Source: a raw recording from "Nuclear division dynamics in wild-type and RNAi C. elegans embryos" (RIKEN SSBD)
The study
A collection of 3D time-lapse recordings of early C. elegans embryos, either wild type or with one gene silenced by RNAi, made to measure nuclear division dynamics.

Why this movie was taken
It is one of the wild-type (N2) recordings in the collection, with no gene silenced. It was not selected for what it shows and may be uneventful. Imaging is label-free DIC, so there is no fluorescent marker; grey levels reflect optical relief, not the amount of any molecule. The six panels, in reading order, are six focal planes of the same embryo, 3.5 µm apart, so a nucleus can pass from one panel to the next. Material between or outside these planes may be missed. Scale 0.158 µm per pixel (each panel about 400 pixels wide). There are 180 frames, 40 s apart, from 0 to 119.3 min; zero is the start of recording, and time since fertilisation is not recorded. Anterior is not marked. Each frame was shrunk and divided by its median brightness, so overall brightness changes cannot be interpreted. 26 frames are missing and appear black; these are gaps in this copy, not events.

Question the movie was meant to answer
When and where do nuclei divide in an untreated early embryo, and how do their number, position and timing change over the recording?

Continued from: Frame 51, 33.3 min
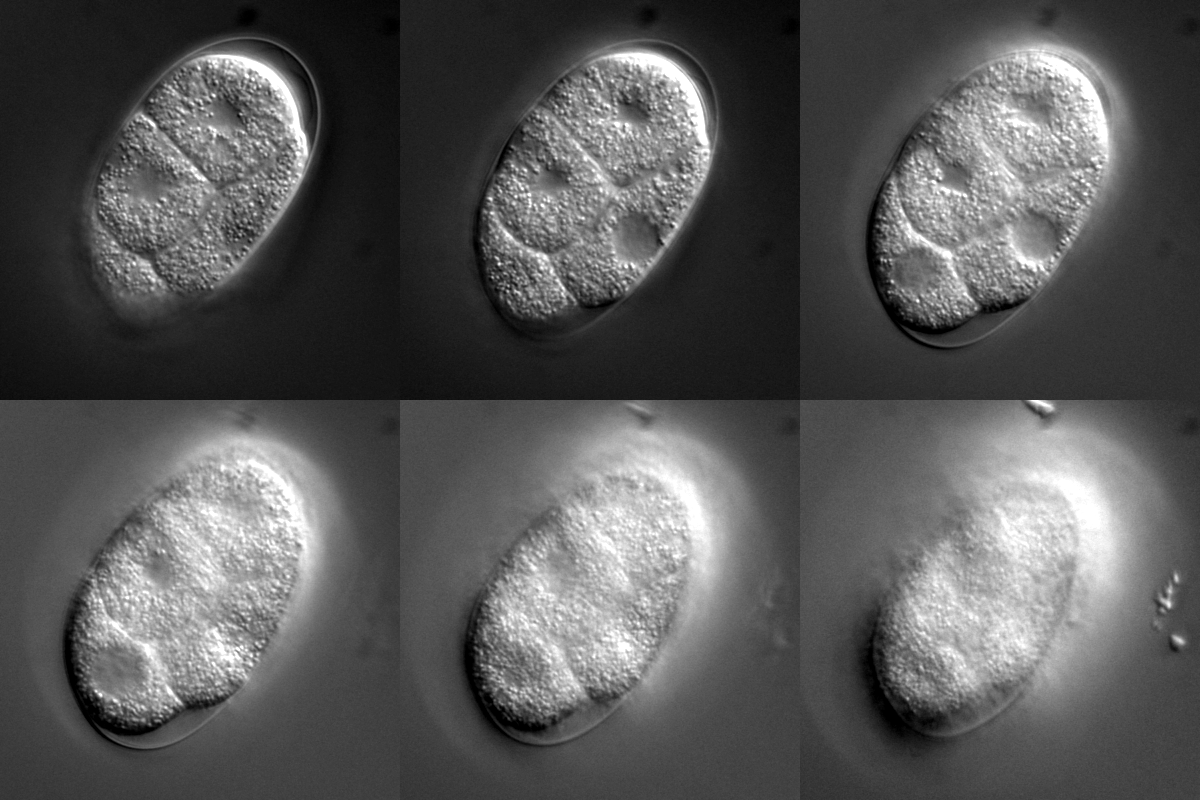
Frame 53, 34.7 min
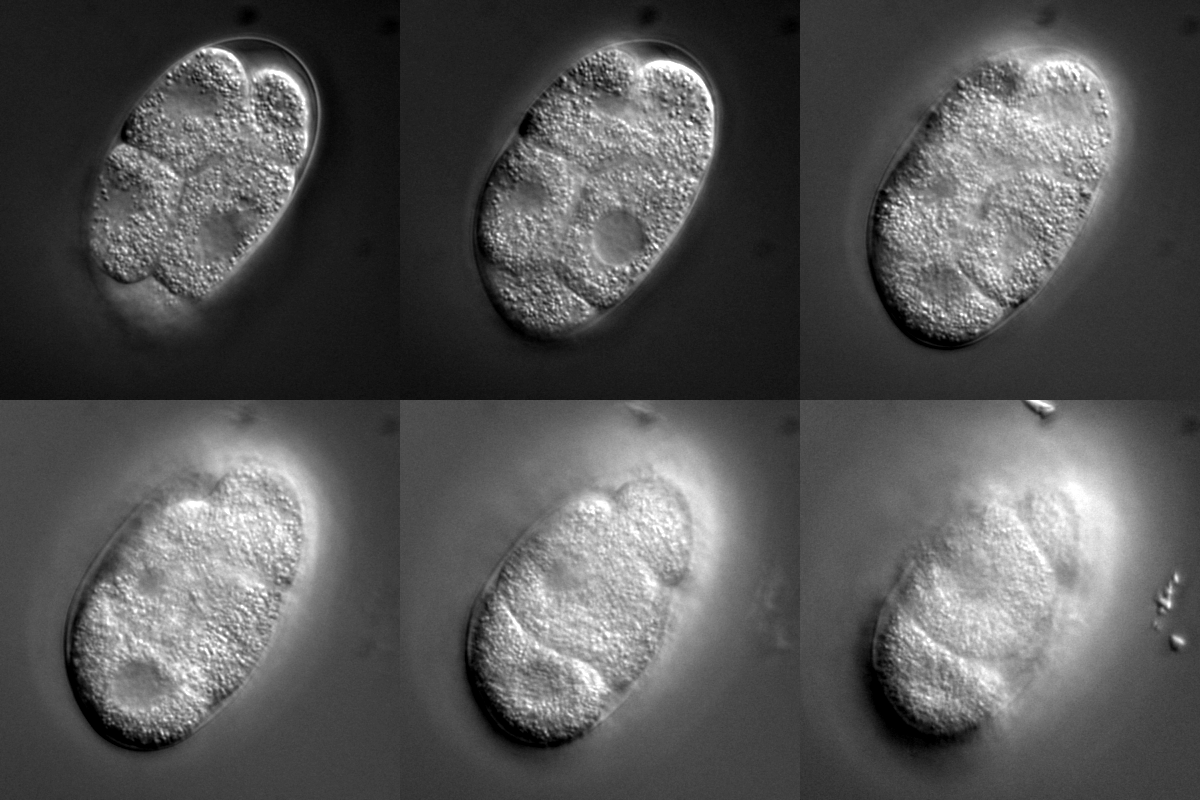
ABa and ABp are cleaving together, taking the embryo toward six cells within about 1.3 min. ABa's cleft separates an upper daughter from one that continues into the deeper planes near the anterior pole. ABp now occupies both the upper planes, on its outer side, and the fifth and sixth planes, where another rounded cell borders P2. This supports spindles running largely in depth, so these are probably left–right divisions, though complete closure cannot be judged.

Both deep daughters lie more anterior than their sisters. In other work, chiral actomyosin flows skew these spindles, placing the left daughters (ABal, ABpl) ahead of the right and establishing left–right asymmetry. The deep side is therefore probably left, if image handedness is preserved.

EMS and P2 keep clear nuclei, in the second and fourth planes. EMS's has moved away from its outer surface, probably through centering. P2 fills the gap at the posterior eggshell, probably displaced as the AB cells elongate.

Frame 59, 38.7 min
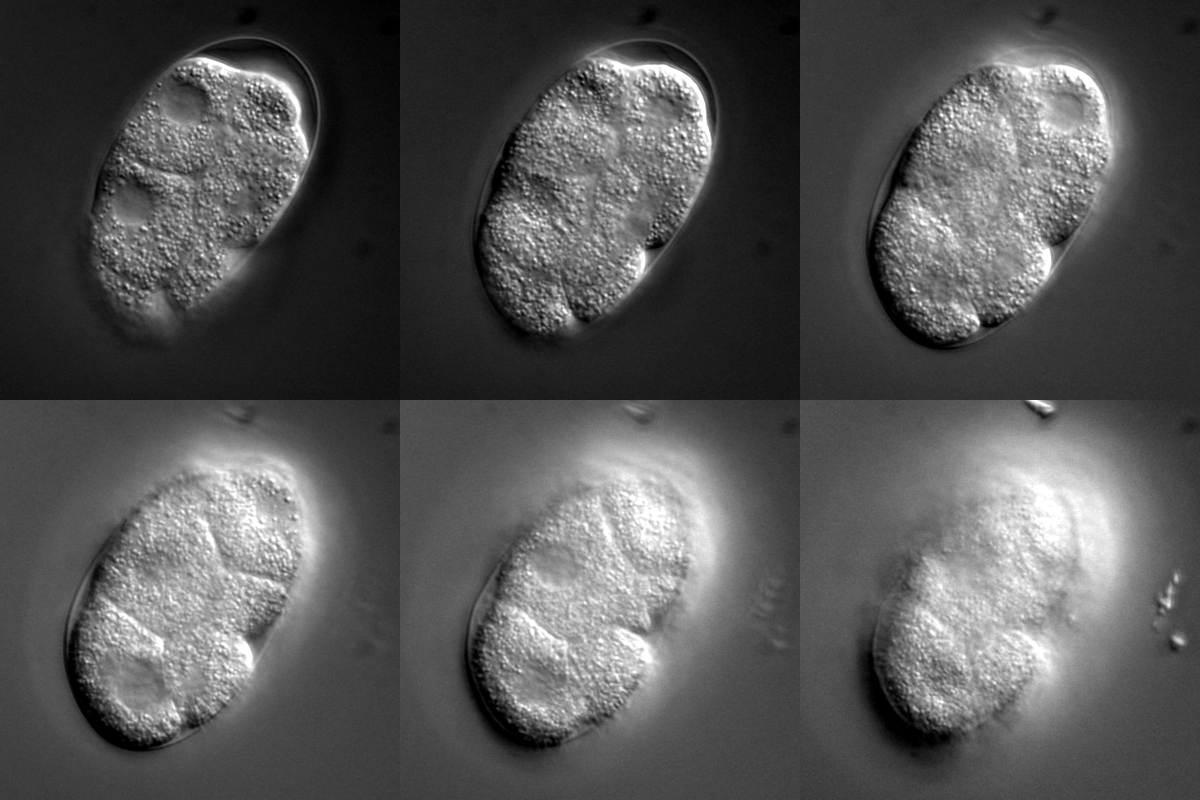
EMS is now dividing, taking the embryo from six cells toward seven, with P2 still lagging. EMS's nucleus loses its crisp outline at about 36.0 min and becomes an irregular clear zone, consistent with nuclear envelope breakdown. By 38.7 min a sharp notch cuts into its outer surface through several planes, separating a posterior daughter beside P2 (probably E) from a more anterior one (probably MS). Complete closure cannot be judged. In other work, Wnt and MES-1/SRC-1 signaling from P2 orients this spindle along the anterior–posterior axis and specifies E as the gut founder; the cleavage direction here fits.

The AB daughters return to interphase: by 38.7 min nuclei are distinct in ABar and ABpr in the first plane, ABal in the third and ABpl in the fifth. Those depths confirm left–right divisions, and both deep nuclei sit farther anterior than their sisters', supporting the skew. ABal and ABar flatten together as mitotic rounding relaxes.

P2 keeps a large nucleus in the fourth plane.

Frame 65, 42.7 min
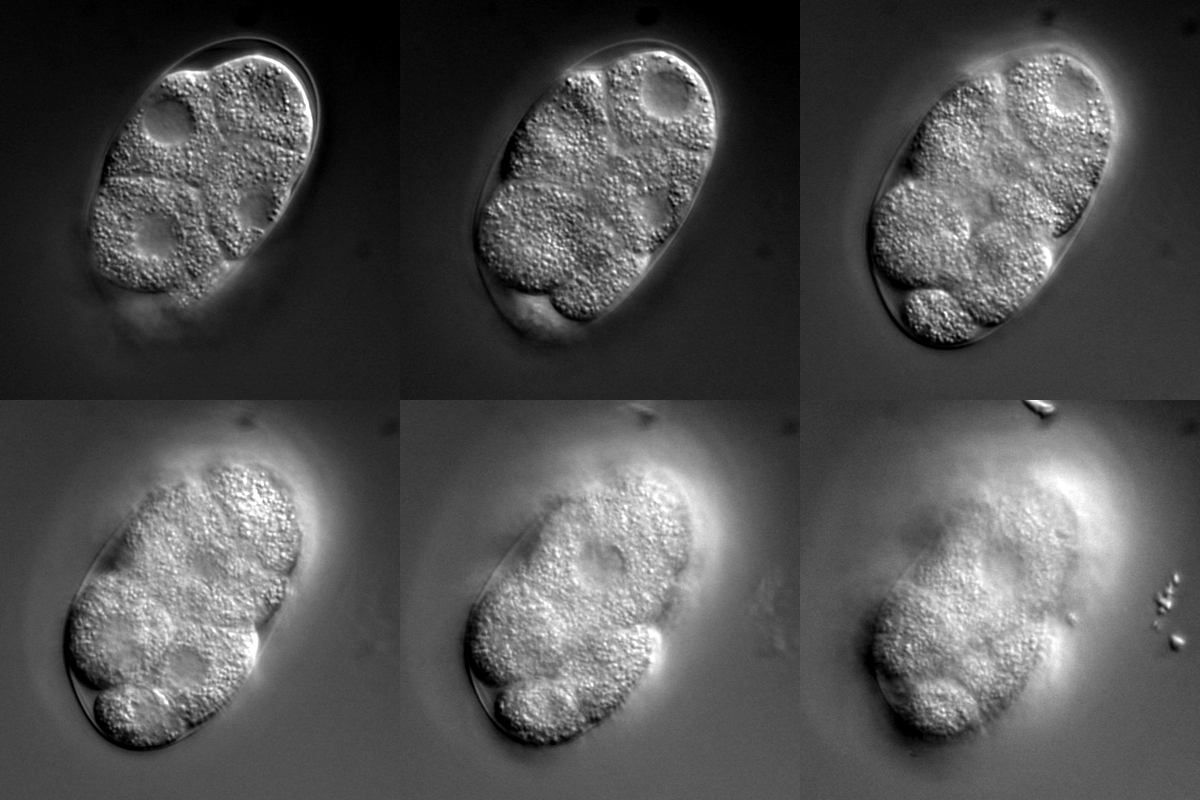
P2 completes the round by dividing unequally, bringing the embryo to eight cells: four AB granddaughters, MS, E, C and P3. Its nuclear outline blurs at 39.3 min and dissolves into an irregular clear zone by about 40.0 min, consistent with envelope breakdown. A gap opens at the eggshell by 41.3 min, and by 42.7 min a deep cleft separates a small rounded cell at the posterior pole (P3) from larger C; final abscission cannot be judged. The nuclei therefore broke down in the order ABa/ABp, EMS, P2, with P2 roughly 3–4 min behind EMS.

P3 forms against E. In other work, P2's polarity is reoriented by MES-1/SRC-1 signaling from the EMS side, keeping the germline precursor beside the gut lineage; this placement fits.

MS and E rebuild nuclei, in the first two and the third-to-fourth planes respectively, confirming two nucleated EMS daughters. Their outer notch shallows, probably as cortical tension falls. The four AB nuclei remain visible, so their next mitosis is not yet evident.

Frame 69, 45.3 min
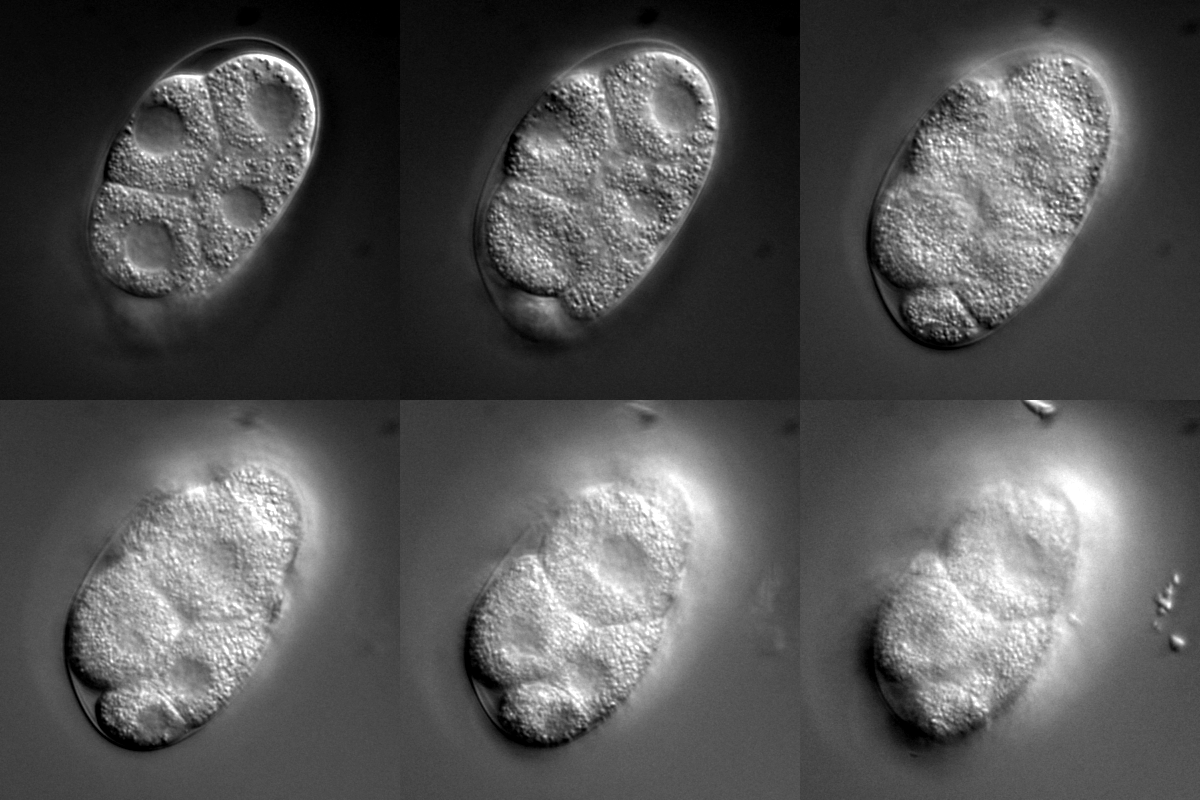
The eight-cell embryo stays in interphase while its cells rearrange. The four AB nuclei remain round and sharp-edged, with no sign of envelope breakdown. ABpl's does not clearly widen, but its center moves roughly 4–5 µm ventrally and anteriorly along the left side between 42.7 and 45.3 min. MS's nucleus becomes crisp in the first plane, probably as import swells it during S phase. C, born last, now appears to have a nucleus in the fifth plane, while P3's clear zone is still ambiguous, consistent with P2's late division.

From 44.0 min, ABpl becomes sharply bounded from C and E in the deep planes, and the notch beside E at the ventral surface fills in. Together with its moving nucleus, this suggests that ABpl itself is shifting and spreading along the left side as tension and adhesion readjust.

ABal's nucleus meanwhile becomes prominent in the first two planes, whereas E's remains deep. Unequal shifts like these fit local rearrangement better than simple focus drift, though a slight roll may contribute. P3 stays compact beside C and E.

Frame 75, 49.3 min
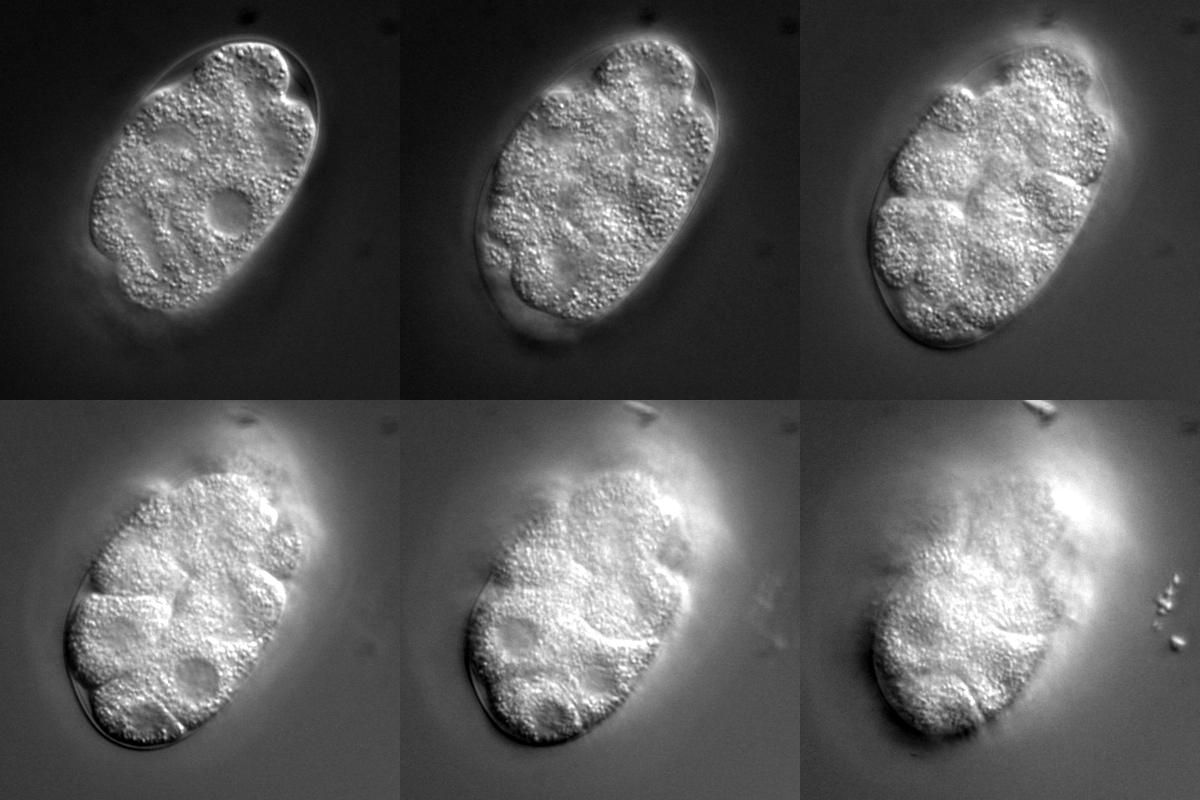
The four AB granddaughters enter mitosis nearly together and begin cleaving, taking the embryo from eight cells toward twelve while MS, E, C and P3 stay in interphase. The large AB nuclei lose their round outlines in the upper planes at about 47.3–48.0 min, consistent with envelope breakdown. ABal's furrow indents at 48.7 min and deepens between its anterior tip and ventral side by 49.3 min. Notches also appear around ABar, ABpr and probably ABpl, but not every cleavage plane can be traced and closure is uncertain.

AB-lineage furrows at about 21.3, 34.7 and 49.3 min give cycles of roughly 13 and 15 min, so synchrony persists as the cycle slows slightly.

MS keeps a sharp nucleus, and those of E and C enlarge and become clearer, probably through import during S phase. P3's nucleus is now distinct, resolving the earlier ambiguity and confirming that P2 produced two nucleated daughters. Rounding AB cells probably sharpen the borders with their interphase neighbours.

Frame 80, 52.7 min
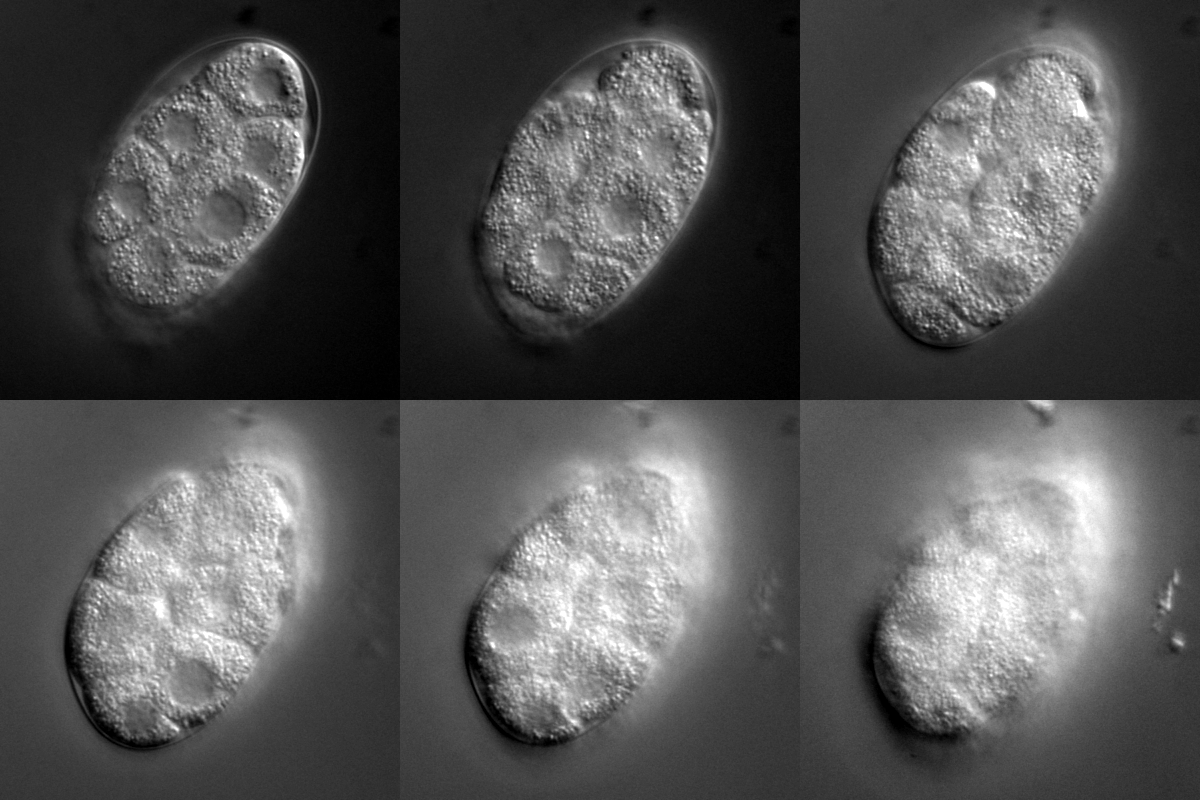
The AB lineage finishes its division round and returns to interphase, so the embryo has most likely reached twelve cells: eight AB descendants plus MS, E, C and P3. The clefts around the anterior and dorsal AB cells are still deep at 50.0 min. By 51.3 min small yolk-poor nuclei are reforming in the new daughters, about 2 min after furrowing, and by 52.7 min they are rounder. At least five lie in the two upper planes, the most posterior being clearest in the second, and another probably lies near the anterior pole in the fifth. Not all eight can be traced.

The daughters relax as they exit mitosis. The notches at the anterior end and dorsal surface shallow, mainly between 51.3 and 52.7 min, probably because cortical tension falls and contacts spread.

MS, E and C keep large nuclei, and P3's is fainter. MS's, now prominent in the second plane too, has a softer rim, but its persistence argues against nuclear envelope breakdown. These four cells still lag the AB lineage.

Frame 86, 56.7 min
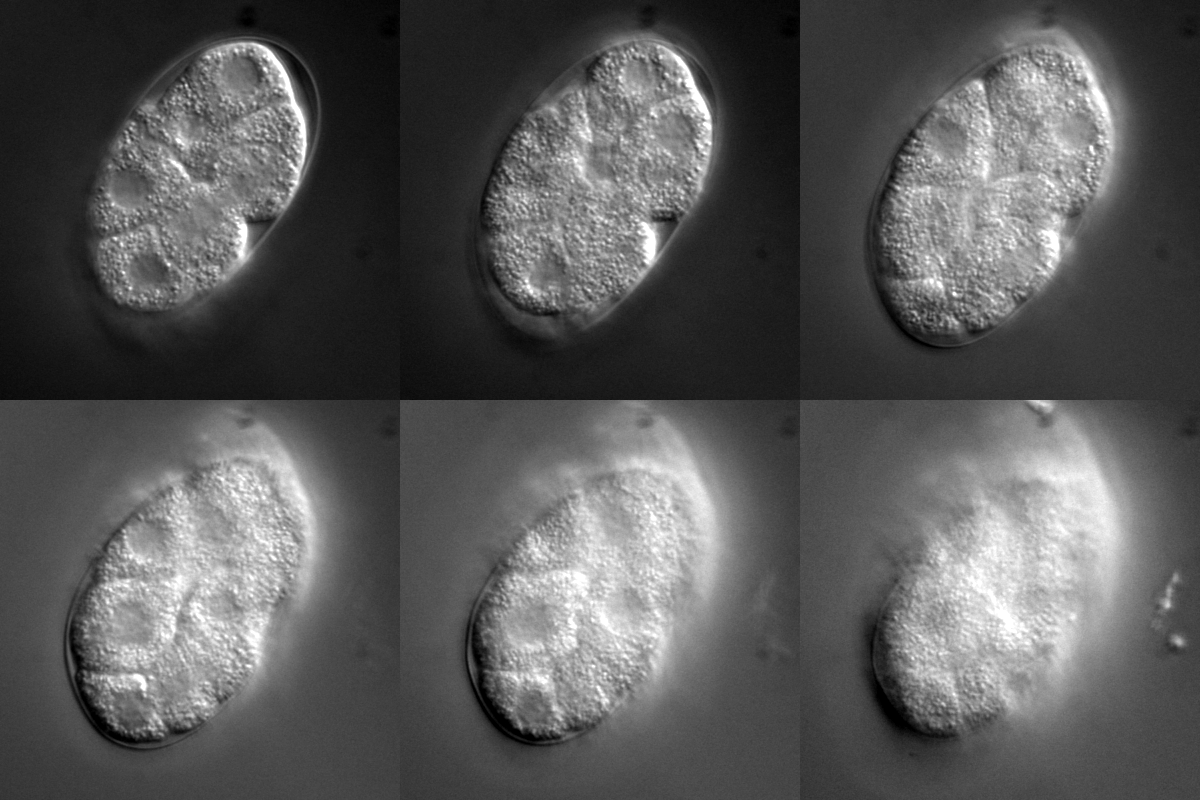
MS is now dividing, followed closely by E, while the AB descendants, C and P3 remain in interphase. MS's nuclear outline softens by 54.0 min, is only a faint clear zone at 54.7 min and is gone by 55.3 min, consistent with envelope breakdown. A notch then cuts into its ventral outer surface at 56.0 min and deepens through the upper three planes by 56.7 min. Its position suggests anterior and posterior daughters (probably MSa and MSp), but the furrow has not visibly closed. The rapid ingression probably reflects RhoA-driven actomyosin constriction after anaphase onset.

E keeps a broad clear nucleus in the fourth plane through 55.3 min, which blurs and is lost there by 56.7 min, probably as E enters mitosis. MS therefore furrows about 17–18 min after EMS did, a longer cycle than AB's.

C and P3 keep recognizable nuclei in the fourth and fifth planes. Several AB nuclei enlarge, as expected during S phase.

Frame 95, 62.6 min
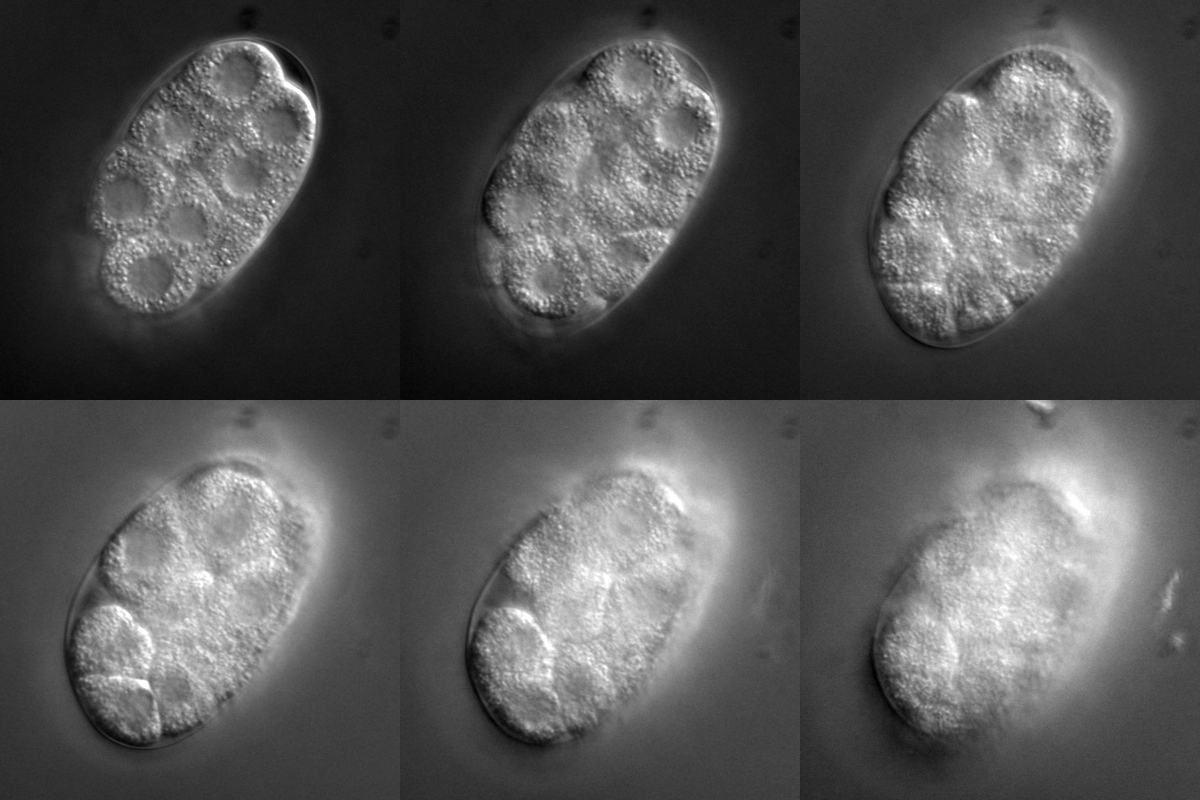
The non-AB lineages carry their divisions through in the order MS, E, C, taking the embryo from twelve toward fifteen cells. MS's daughters rebuild nuclei by 60.0 min. These become two crisp discs in the first plane, one behind the other along the ventral side, confirming MSa and MSp. Their outer notch fills in, as expected when mitotic cortical tension falls.

E's furrow indents at 57.3 min and is deep by 58.7 min. One daughter lies beside P3 (probably Ep), the other farther anterior (probably Ea), each later with a nucleus.

C loses its nuclear outline between 57.3 and 60.0 min, consistent with envelope breakdown. A dorsal notch appears at 61.3 min, and by 62.6 min a rounded cell stands out against P3. This is probably one C daughter; its sister and the furrow's closure cannot be traced. Furrow-to-furrow cycles are therefore about 19 min for E and C, longer than MS's.

AB nuclei remain large and sharp, so the next AB mitosis has not visibly begun. P3 has not cleaved.

